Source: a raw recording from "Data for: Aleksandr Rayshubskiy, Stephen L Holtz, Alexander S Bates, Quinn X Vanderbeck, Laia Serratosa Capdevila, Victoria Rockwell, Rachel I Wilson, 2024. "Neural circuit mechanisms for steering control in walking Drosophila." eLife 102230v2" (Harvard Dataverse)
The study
The authors study neural circuits that control steering in walking Drosophila. This part of the deposit is two-photon volumetric imaging of the central complex in living flies, inferred to be tethered on a ball: 177 trials from four experimental and four control flies. Walking is not shown.

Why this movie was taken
It is one trial of many, not chosen for its content. From file labels, GCaMP6f is inferred in E-PG compass neurons and the ATP-gated channel P2X2 in P-EN1 neurons; controls lack the P-EN1 driver. Top: green is inferred GCaMP6f, magenta the red detector (source unknown). Bottom: green dF/F of the same field, black-red-yellow-white for 0 to 2.3, baseline each pixel's 20th percentile. 250 frames, 0.2421 s each, 0 to 60.5 s. Inferred puffs (presumably ATP; dose and site unknown) at 12.8, 29.5, 44.6 and 50.8 s. Each frame averages 3 volumes of 16 planes, so depths overlap; smoothed, no motion correction, so brain movement can change dF/F. Neuropil unnamed (possibly ellipsoid body, oblique) and may extend out of the field; orientation and scale unknown.

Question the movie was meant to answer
Where in the field is the green signal high or low over the trial, and does its level or position change around the puff times or at other times?

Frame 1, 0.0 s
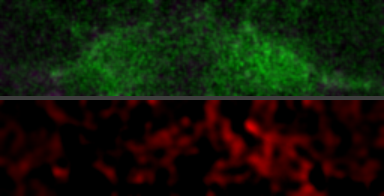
The labelled cells are probably E-PG neurons, the fly's compass. In other studies, their dendrites tile the ellipsoid body, and recurrent excitation with broad inhibition confines activity to one bump whose position tracks heading. P-EN1 neurons, driven by turning signals, carry activity from the protocerebral bridge back to the ellipsoid body with an angular offset, which pushes the bump around. If P-EN1 cells carry P2X2, an ATP puff should open this cation channel, depolarize them and so excite or shift E-PG activity indirectly. The trial can show whether calcium in the compass changes level or place around the puffs, the first of which is due at 12.8 s.

For now the network is before any puff in this trial, with modest calcium that leans to one side. GCaMP6f outlines two broad lobes of neuropil joined by a dimmer middle, and one lobe is brighter. That alone could reflect more labelled arbor or better focus, but dF/F is also somewhat higher and more continuous there, which suggests slightly raised activity, possibly a weak bump. The patches are low on the scale and similar ones lie outside the lobes, so much of this fine pattern is probably noise. One frame cannot establish a heading signal.

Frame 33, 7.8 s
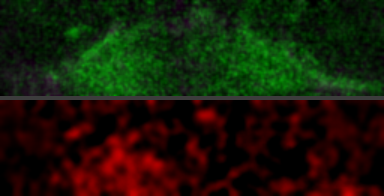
The compass network carries its activity from one lobe to the other without any puff in this trial, so the change is probably internally driven or follows the fly's turning, which we cannot see. Calcium is first raised in the initially brighter lobe (1.2 s), where thin streaks along both lobe margins are brain movement. That lobe fades, refills briefly around 3.0 s (about 0.8), and then a focus near 1.0 holds at the cut-off edge close to the midline from 3.9 to 4.9 s. At 5.1 s a stronger one, at roughly 1.5, lies along the same edge in the opposite lobe. It weakens, and by 6.8 to 7.3 s a second rise fills that lobe more broadly, while the first stays low.

This ordered sequence, lobe to midline edge to opposite edge to opposite lobe, strengthens the idea of one bump. It looks like a bump sliding along the lower visible part of the ring rather than a single jump, with P-EN1 input a plausible driver. Part of its path may still lie in the unseen ring, because the signal is weak and runs along the cut-off edge.

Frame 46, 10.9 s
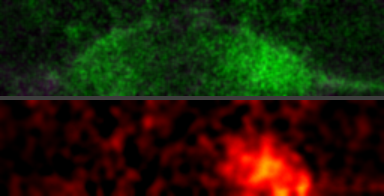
The compass network loses its weak activity in one lobe, then abruptly builds a stronger focus in the other, about 2 s before the first listed puff, so ATP is an unlikely cause. Calcium in the lobe active at 7.8 s thins over the next 2 s, leaving patches toward the midline that barely exceed noise. Between 10.4 and 10.9 s, dF/F in the initially brighter lobe climbs from near baseline to a peak of roughly 1.4. The raw GCaMP6f brightens with it while the lobe outlines hold still and the opposite lobe stays low, so sideways brain movement is a poor explanation.

One compact focus with the rest quiet fits a bump held by local excitation and broad inhibition. No bridging activity crosses the midline, so the bump may have jumped or come round through the unseen ring. In other studies, the E-PG bump grows stronger as flies turn faster (PMC5440168); perhaps this fly began turning.

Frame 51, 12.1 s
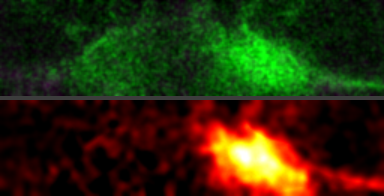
The compass network lets its new focus sag and then rebuilds it in the same lobe, much stronger, still about 0.7 s before the first listed puff. GCaMP6f signal there falls by about half by 11.4 s, recovers to its earlier level by 11.7 s, and reaches the top of the scale, about 2.3, by 12.1 s. The opposite lobe stays low and does not brighten during the dip, so the bump did not visibly swap sides. The drive may have lapsed briefly, although a short movement in depth could also cause the dip.

The rebuilt focus is centred slightly nearer the midline than at 10.9 s, a small shift that remains after sideways brain movement is allowed for, so perhaps a small heading change. With one lobe strongly active and the other quiet, broad inhibition remains plausible. The thin process leaving the active lobe also brightens at 12.1 s, and since the brain has moved little, calcium is probably rising in E-PG neurites there. Such strong spontaneous activity means a high signal after 12.8 s will not by itself show an ATP effect.

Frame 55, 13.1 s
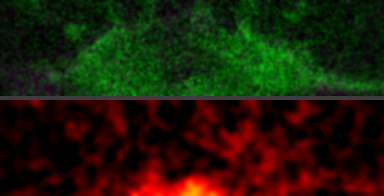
The compass network abruptly loses the focus in its active lobe and gains one in the midline neuropil at the cut-off edge, about 0.3 s after the first listed puff. Calcium in the lobe was already easing from about 2.3 to a peak near 1.7 between 12.1 and 12.6 s, then changed little at 12.9 s. By 13.1 s that lobe is near background, the thin process has dimmed, and the new edge focus reaches roughly 1.4.

This fits ATP opening P2X2 in P-EN1 cells: their drive could build a bump at a new position while broad inhibition quenches the old one. Still, the dip at 11.4 s shows that fast losses also occur without a puff, and a fly's turn could move the bump. Sideways brain movement is too small here to carry one focus away and bring another in, although a change of depth cannot be excluded. A drop this fast suggests that firing in the old wedge stopped almost at once. Whether the new focus persists will help separate these.

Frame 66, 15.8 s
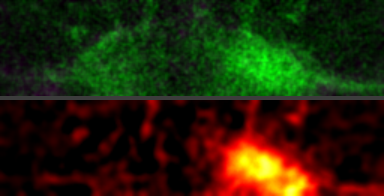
The compass network holds its new midline focus for about 2 s after the puff, then returns activity to the lobe that was active before it. Calcium at the cut-off edge climbs to the top of the scale, about 2.3, by 13.3 to 13.6 s and weakens to about 1.4 by 14.8 s, while the lobe interior stays near baseline. By 15.3 s the edge focus has nearly gone and the lobe is refilling, reaching about 2.0 by 15.8 s.

Persistence strengthens the case that P-EN1 drive displaced the bump and broad inhibition silenced its old site. In other studies, flies rotated off their chosen heading often make corrective turns back to it (PMC10881393); a similar turn could explain the return, but walking is unseen.

A thin arc along the emptied lobe's outer margin lights up just after the focus, peaks near 1.8 at 13.8 s and fades with it. In raw GCaMP6f it is a beaded, looping fibre that runs into the exiting process, and neither the lobes nor the red structures shift enough to create it. It is therefore probably an E-PG neurite filling with calcium, perhaps belonging to the newly active cells, which makes the switch look neural rather than mechanical.

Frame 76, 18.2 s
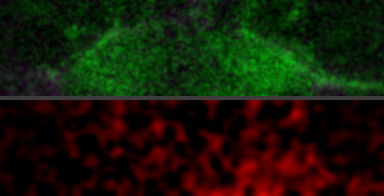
The compass network completes its return to the lobe active before the puff, overshoots its earlier strength, then empties it within about 2 s. Calcium there saturates the dF/F scale (above 2.3) across a broad focus at 16.3 s, 3.5 s after the puff, while the opposite lobe stays low, as broad inhibition would predict. A surge this late is more likely driven by walking or turning than by ATP directly, though rebound after P-EN1 drive wanes is possible.

The process leaving the lobe brightens with this peak and dims with its decline while holding its place, strengthening the idea that calcium rises in E-PG neurites. Decline is uneven: peak dF/F slips to about 1.9 by 17.5 s, falls by about half by 17.7 s, and is near background by 18.2 s.

No replacement focus is visible. A ring attractor usually keeps one bump, so it may now lie in unseen ring, or activity may have weakened as the fly slowed; a depth shift could contribute.

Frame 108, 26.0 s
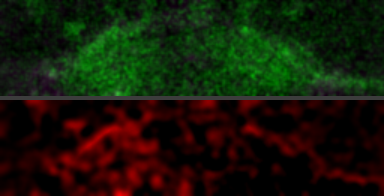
The compass network repeatedly rebuilds a modest focus in the lobe active before the puff, each time losing it within a second or so, then falls quiet there as weak activity gathers in the opposite lobe. With no listed puff since 12.8 s, walking or turning is a likelier driver. Calcium peaks near 0.8 at 18.9 to 19.4 s, near 1.3 at 20.4 s, and near 0.9 at 22.4 and again at 23.3 s, well below the earlier peaks. Between the second and third of these, around 21.6 s, the opposite lobe brightens weakly while this one empties, so activity may briefly have changed sides.

By 23.7 s the lobe is falling to baseline and low, patchy dF/F fills the opposite one, persisting at 26.0 s. This reversal fits one weak bump with broad inhibition, but no crossing is resolved.

At 26.0 s, thin dF/F streaks follow both lobes' margins and the exiting process while the usual lobe stays quiet. The whole brain has shifted slightly at this moment, so these are displaced edges rather than neurite calcium.

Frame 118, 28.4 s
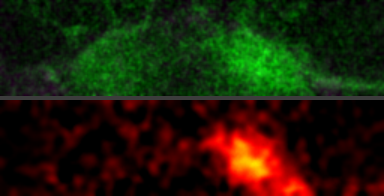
The compass network moves activity back to the lobe that was active before the first puff, first weakly and then in a surge that comes about 1.1 s before the second listed puff. ATP therefore cannot have started it; renewed walking or turning is a likelier driver. Calcium in the opposite lobe lingers as weak patches until about 26.7 s and then thins. A faint patch forms on the midline side of the returning lobe by 27.7 s, gathers deeper inside it at 27.9 s, and by 28.4 s peaks near 1.6, with the raw GCaMP6f brightening too.

This slow start and fast finish fit recurrent excitation amplifying a small bias while broad inhibition keeps the other lobe quiet. The bump seems to fade and rebuild, since no crossing is resolved, although it may have travelled through unseen ring.

The exiting process brightens only a little with this surge, which is weaker and younger than the one at 16.3 s, so its calcium may simply lag behind the lobe. The margin streaks strengthen with a slight brain shift up to 27.7 s and disappear as the brain settles, independently of the focus.

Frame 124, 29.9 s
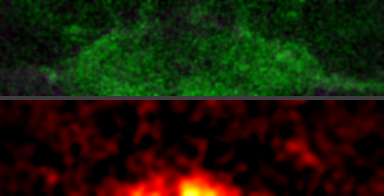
The compass network again builds a focus in the midline neuropil at the cut-off edge, about 0.4 s after the second listed puff, almost repeating the first response in place and delay. Calcium there is barely above background at 29.6 s, yet dF/F peaks near 1.9 by 29.9 s, with a weaker arm reaching toward the opposite lobe and the raw GCaMP6f brightening too. This recurrence makes a chance turn less likely and favours ATP-driven P-EN1 cells exciting E-PG neurons at a fixed site.

The old bump was already fading, however. Its lobe peaks near 1.9 at 28.7 s, falls to about 1.0 by 29.2 s, before the puff, and is near 0.6 at 29.6 s, so ATP did not start that decline; broad inhibition may only have finished it.

At 29.9 s the looping fibre on the emptied lobe's outer margin begins to brighten again, as it did after the first puff. The lobes and their surroundings hold their positions closely across this puff, so a brain shift is a poor explanation and E-PG neurite calcium a better one.

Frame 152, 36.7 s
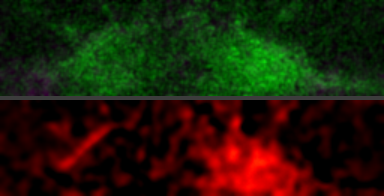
The compass network repeats its first puff response: the midline focus saturates the dF/F scale (about 2.3) by 30.1 s and still does at 31.1 s, then shrinks to a weak remnant near 0.7 by 32.3 s, almost 3 s after the puff. This similar duration favours a transient P-EN1 drive that fades as ATP clears or P2X2 closes. The looping fibre on the emptied lobe's margin brightens to roughly 1.6 slightly after the focus and fades with it, while the brain barely moves, which supports a neural switch.

The aftermath differs. From 31.8 to 32.8 s the remnant spreads along the cut-off edge toward the opposite lobe, which brightens weakly, so the bump may at first drift away from its old site. Calcium then stays near baseline until 35.5 s, before broadly refilling the lobe active before the puff, to about 1.0 by 36.7 s, with brighter raw GCaMP6f. The earlier refill began within 3 s of its puff, so this much later return argues against a fixed rebound and fits renewed walking or turning. During the quiet the bump may have weakened or lain in unseen ring. The brain is moving at 36.7 s, hence the streak along the opposite lobe's margin, but the broad refill remains when that is allowed for.

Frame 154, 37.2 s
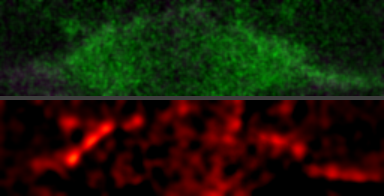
The compass network loses its refilled focus within about 0.5 s, with no listed puff since 29.5 s, so falling internal drive, perhaps from a pause or turn, is likelier than ATP. Calcium in the active lobe falls from about 1.0 at 36.7 s to patches at 36.9 s and is low by 37.2 s, with raw GCaMP6f dimming too. The loss remains when brain movement is allowed for. The opposite lobe's interior stays low, so the bump did not visibly swap sides. It may have weakened or moved into unseen ring.

The brain makes one of its largest sideways shifts of the trial here, so some changes are not calcium. As the focus fades, dF/F streaks of about 1.1 line the opposite lobe's margin and the exiting process appears to brighten; both are displaced edges, and the process shows no rise once followed to its new place.

This is a useful comparison for the puffs. The brain moves several times farther here than after either earlier puff, yet the cut-off edge beside the midline holds only a weak patch, near 0.7, and the looping fibre stays almost dark. Movement therefore does not produce the strong midline focus.

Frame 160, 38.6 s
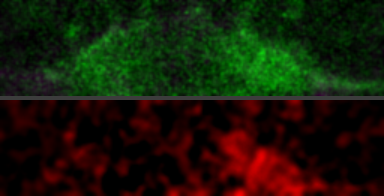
The compass network rebuilds a modest focus in the lobe active before the first puff, with no listed puff since 29.5 s, so internal drive or a turn is likelier than ATP. Calcium in that lobe's interior stays low through 37.7 s, turns patchy at 37.9 s, and fills it broadly by 38.1 s. It thins slightly at 38.4 s, then gathers again at 38.6 s, peaking near 0.8, well below the puff-period peaks, while the opposite lobe stays low. The raw GCaMP6f brightens too.

The streaks along the opposite lobe's margin and the exiting process fade as the brain settles back over the same half second. The return of the focus is not a product of that settling, because lobe calcium rises from near baseline to a clear plateau when followed in place. During the gap, weak patches line the cut-off edge from the midline into the opposite lobe at 37.4 s, so the bump may briefly have lain near or beyond that edge before returning.

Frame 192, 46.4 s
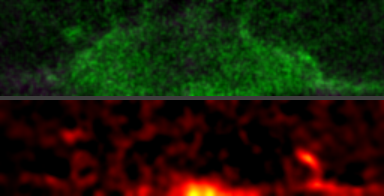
The compass network answers the third puff much as it did the first two: the active lobe empties and a strong focus appears in the midline neuropil at the cut-off edge. E-PG calcium was weak and patchy from 39.8 to 42.5 s, slightly higher in the opposite lobe. It then surged in the usual lobe by 43.5 to 43.7 s, peaking near 1.6 about 0.9 s before the puff, so ATP did not cause that surge, and a moderate bump was still there when the puff came. By 45.0 s, 0.4 s after the puff, the lobe has emptied and the midline focus is near 1.5; by 45.2 s it saturates (about 2.3), with an arm toward the opposite lobe. At 46.4 s the focus is smaller but still near 1.8.

Three similar responses strengthen the case for P-EN1-driven excitation. Because the same lobe was active before each puff, a fixed target cannot be separated from a fixed offset.

The looping fibre on the emptied lobe's margin again brightens a few tenths of a second after the focus and outlasts its peak, as calcium in a slower-filling E-PG neurite might. The lobes hardly move across this puff, so a brain shift cannot account for the switch.

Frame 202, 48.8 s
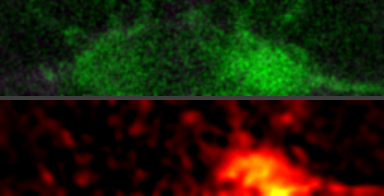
The compass network carries its activity from the midline back to the usual lobe, holds it there weakly, then amplifies it. The midline focus is still near 1.9 at 46.9 s, 2.3 s after the puff, but E-PG calcium already extends from it along the cut-off edge into the lobe. By 47.1 s both sites are active, and by 47.6 s the midline has largely emptied while the lobe holds a broad signal near 1.0. This is the clearest view yet of a bump returning through neighbouring neuropil, with the centre of the edge activity creeping toward the lobe over about 1.5 s, although one site fading as the other grows would look similar.

The looping margin fibre dims over the same period, in step with the midline focus rather than with any brain movement, which stays small. The later surge, to about 1.8 between 48.4 and 48.8 s, happens when the fibre is nearly dark and raw GCaMP6f brightens inside the lobe.

The return begins about as soon as after the first puff, far sooner than after the second. Waning P-EN1 drive may release the bump, with unseen turning setting when it returns and strengthens. The surge precedes the fourth puff by 2 s.

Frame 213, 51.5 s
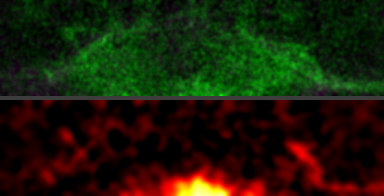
The compass network answers the fourth puff with the same switch, this time from a strong, sustained bump. E-PG calcium in the usual lobe stays near or above 2.0 from 49.3 s and saturates the scale at 50.5 s, with the opposite lobe quiet, as recurrent excitation and broad inhibition would predict. At 51.0 s the lobe still peaks near 1.8. One frame later, about 0.5 s after the puff, it is near background and the midline focus is already about 1.9 at the cut-off edge; the focus approaches saturation by 51.5 s.

Because this bump was not clearly fading beforehand, its loss is more convincingly puff-linked than after the second puff. P-EN1 drive seems able to override even a strong bump, with no obvious loss of response 6 s after the third puff. The starting lobe is again the same, so fixed target and fixed offset remain inseparable.

The looping margin fibre lights up again by 51.5 s without any outward shift of the lobe, so movement does not explain the drop. Before the puff the exiting process was bright while the margin fibre was dark; after it the process dims and the fibre brightens. Different E-PG neurites thus seem to fill with calcium as the bump changes place.

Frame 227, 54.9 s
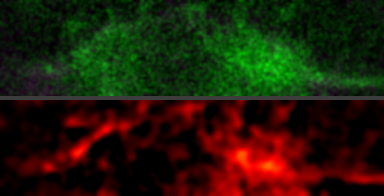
The compass network lets its puff-evoked midline focus shrink, then re-forms activity in the usual lobe, for the fourth time. E-PG calcium at the cut-off edge still saturates (about 2.3) at 52.0 s. From 52.7 to 53.2 s it spreads along the edge into the opposite lobe's border, reaching about 1.5 there, then narrows to a weak remnant by 54.0 s, about 3 s after the puff. This similar duration again fits P-EN1 drive waning as ATP clears or P2X2 closes. The usual lobe fills weakly from the edge by 54.4 s and reaches about 1.2 deeper inside by 54.9 s, while the opposite lobe's interior is low again. The bump therefore seems to lean first away from the old site and then back to it, though the first excursion is brief and may only be a broadening.

The looping margin fibre peaks near 1.8 at 52.0 s, just after the focus is strongest, and fades with it, as an E-PG neurite driven by the same cells would. At 54.9 s the streak along the opposite lobe's margin and the apparent brightening of the exiting process have a different origin: the brain has shifted, and the process shows no clear rise when followed in place.

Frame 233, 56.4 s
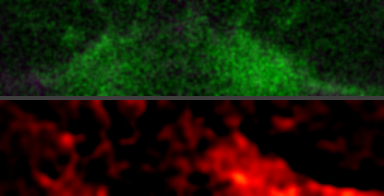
The compass network keeps its re-formed activity in the usual lobe, holding a moderate level rather than surging as it did after the first and third puffs. E-PG calcium there flickers between dF/F peaks of about 0.8 and 1.2 from 54.9 to 56.4 s, while the opposite lobe's interior stays low and patchy. Recurrent excitation with broad inhibition would hold one bump this way. Saturating surges are therefore not a fixed rebound from P-EN1 drive, and unseen walking or turning more plausibly sets the gain.

The focus lies closer to the cut-off edge by 56.4 s, but this is probably not a heading change. The exiting process and lobe outline move the same way in raw GCaMP6f, leaving dark dF/F where the margin was and a bright band where the process now lies, so the brain itself has shifted. That brightening is not evidence for neurite calcium.

The opposite margin's streak persists until 55.6 s without a strong midline focus, again suggesting that modest movement alone does not create one.

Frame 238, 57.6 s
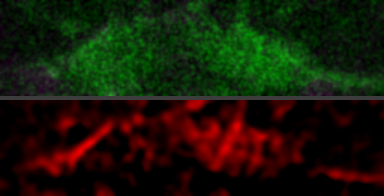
The compass network lets its activity in the usual lobe fade gradually, and no replacement forms in the midline neuropil. E-PG calcium there slips from a dF/F peak near 1.2 at 56.4 s to broken patches of about 0.7 by 57.6 s, while the opposite lobe's interior stays low. The fade remains when brain movement is allowed for. With no listed puff since 50.8 s, weakening internal drive, perhaps from slower walking, is a likely cause. The slow, partial fade contrasts with the near-complete loss within about 0.5 s of the fourth puff, so an active quenching process there remains plausible.

The remaining signal lies farther from the cut-off edge, mostly because the brain has moved back, undoing the shift seen at 56.4 s. A small drift toward the midline is left over and could be a slight heading change, but the patches are too weak to be sure. The opposite margin's streak peaks near 1.1 at 57.3 s, still without a strong midline focus, adding to the evidence that movement alone does not produce one.

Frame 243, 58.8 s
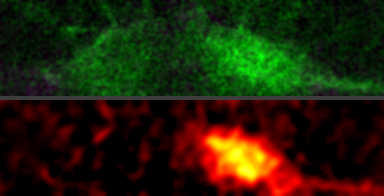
The compass network reverses its fade and surges in the usual lobe about 8 s after the last listed puff, so internal drive, perhaps from renewed walking or turning, is likelier than ATP. E-PG calcium there stays patchy, with dF/F peaks near 0.8, through 58.1 s. It gathers inside the lobe at 58.3 s, then climbs to about 1.1 at 58.6 s and 1.8 at 58.8 s. This slow start and fast finish again fit recurrent excitation. The opposite lobe was already quiet and stays so, which is compatible with broad inhibition but does not show it acting.

The opposite margin's streak fades during the surge as the brain settles. Lobe calcium still about doubles between 58.6 and 58.8 s when followed in place, so movement cannot produce the rise. The exiting process brightens together with the lobe, also when followed in place, which supports calcium entering E-PG neurites as the bump grows.

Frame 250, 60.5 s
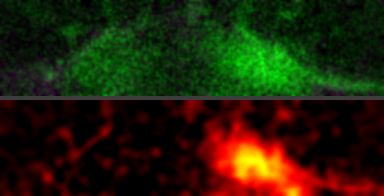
The compass network carries its surge to saturation in the usual lobe, then relaxes to a bump that still holds when the trial ends. E-PG dF/F exceeds 2.3 across most of the lobe by 59.3 s, falls to a peak near 1.8 by 60.3 s and is about the same at 60.5 s, while the opposite lobe stays low. With no puff since 50.8 s, unseen walking or turning remains the likelier driver. This partial decline, with no midline focus, contrasts with the near-complete switch after each puff and supports a puff-linked process beyond ordinary fading.

A second thin process, leaving the lobe's outer tip, brightens with the peak and dims afterwards without moving much, and the exiting process rises and falls with it. Both remain when brain movement is allowed for, so calcium is probably rising in several E-PG neurites of the active wedge, though a depth shift could contribute.

The focus ends slightly farther from the midline as the midline-side part fades. Sideways brain movement is too small to mimic this, so it is perhaps a small heading shift.

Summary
E-PG compass neurons probably hold one activity bump through recurrent excitation and broad inhibition, while P-EN1 cells push it around. Early calcium was weak and moved along the cut-off edge from one lobe to the other (1.2 to 7.8 s). It then built in the lobe that dominated the rest of the trial, saturating dF/F at 12.1 s, before any puff.

Each listed puff was followed within about 0.3 to 0.5 s by loss of activity in that lobe and a strong midline focus at the cut-off edge (13.1, 29.9, 45.0, 51.3 s). The focus lasted roughly 2 to 3 s. Each time a looping fibre on the emptied lobe's margin, probably an E-PG neurite, lit up a few tenths of a second later and faded with the focus. Activity then returned to the usual lobe, within about 2 to 4 s of puffs one, three and four but about 7 s after puff two (36.7 s). Between puffs the lobe faded, refilled and surged (16.3, 28.4, 48.8, 59.3 s), probably with unseen walking or turning. The brain moved only slightly at the puffs, and its largest shifts (36.9 and 56.4 s) produced margin streaks but no midline focus, so movement does not explain the switches. A depth shift cannot be fully excluded.

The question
The movie answers most of this. Signal was usually high in one lobe, as at 15.8, 36.7 and 60.5 s, with the opposite lobe low except for weak activity around 5 to 9, 24 to 27 and 40 to 42 s. After all four puffs the signal moved to the midline edge, as at 51.5 s; the fourth is most convincing because the bump was strong beforehand. Level and position also changed without puffs (12.1, 24.8, 59.3 s), and a weaker midline focus passed at about 4 s, but none matched the puff-evoked one. In trials from two other experimental flies, all nine puffs examined also relocated the bump. In two control trials without the P-EN1 driver, activity showed no consistent relocation, one bump moving as much between puffs as after them and the other being barely active. This favours P-EN1 excitation as the cause, but few trials were compared, and the genotype labels, ATP and walking remain inferred or unseen.

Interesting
1. Activity returned to the same lobe after every puff, twice leaning briefly toward the opposite lobe first (32 and 53 s). The fly may turn to restore its preferred heading, or the network may favour that site. The recurrence is clear, its cause uncertain. Ball tracking with a rotatable visual cue would test whether turns precede the return and whether the home site moves.

2. The puff-evoked focus formed at the same place each time, but always from the same starting lobe. P-EN1 drive could impose a fixed position or a fixed offset. In another experimental fly the landing site differed between puffs, which argues against one fixed position for all cases. Puffing with the bump at many positions would separate these.

3. Different fibres lit up with different bump positions: the exiting process and tip process with the usual lobe, the margin loop with the midline focus. They are probably neurites of the E-PG cells active at each site, so neurite calcium could report the bump even where the ring is cut off. I am fairly confident this is calcium, less sure which cells own each fibre. Single-cell labelling would test it.

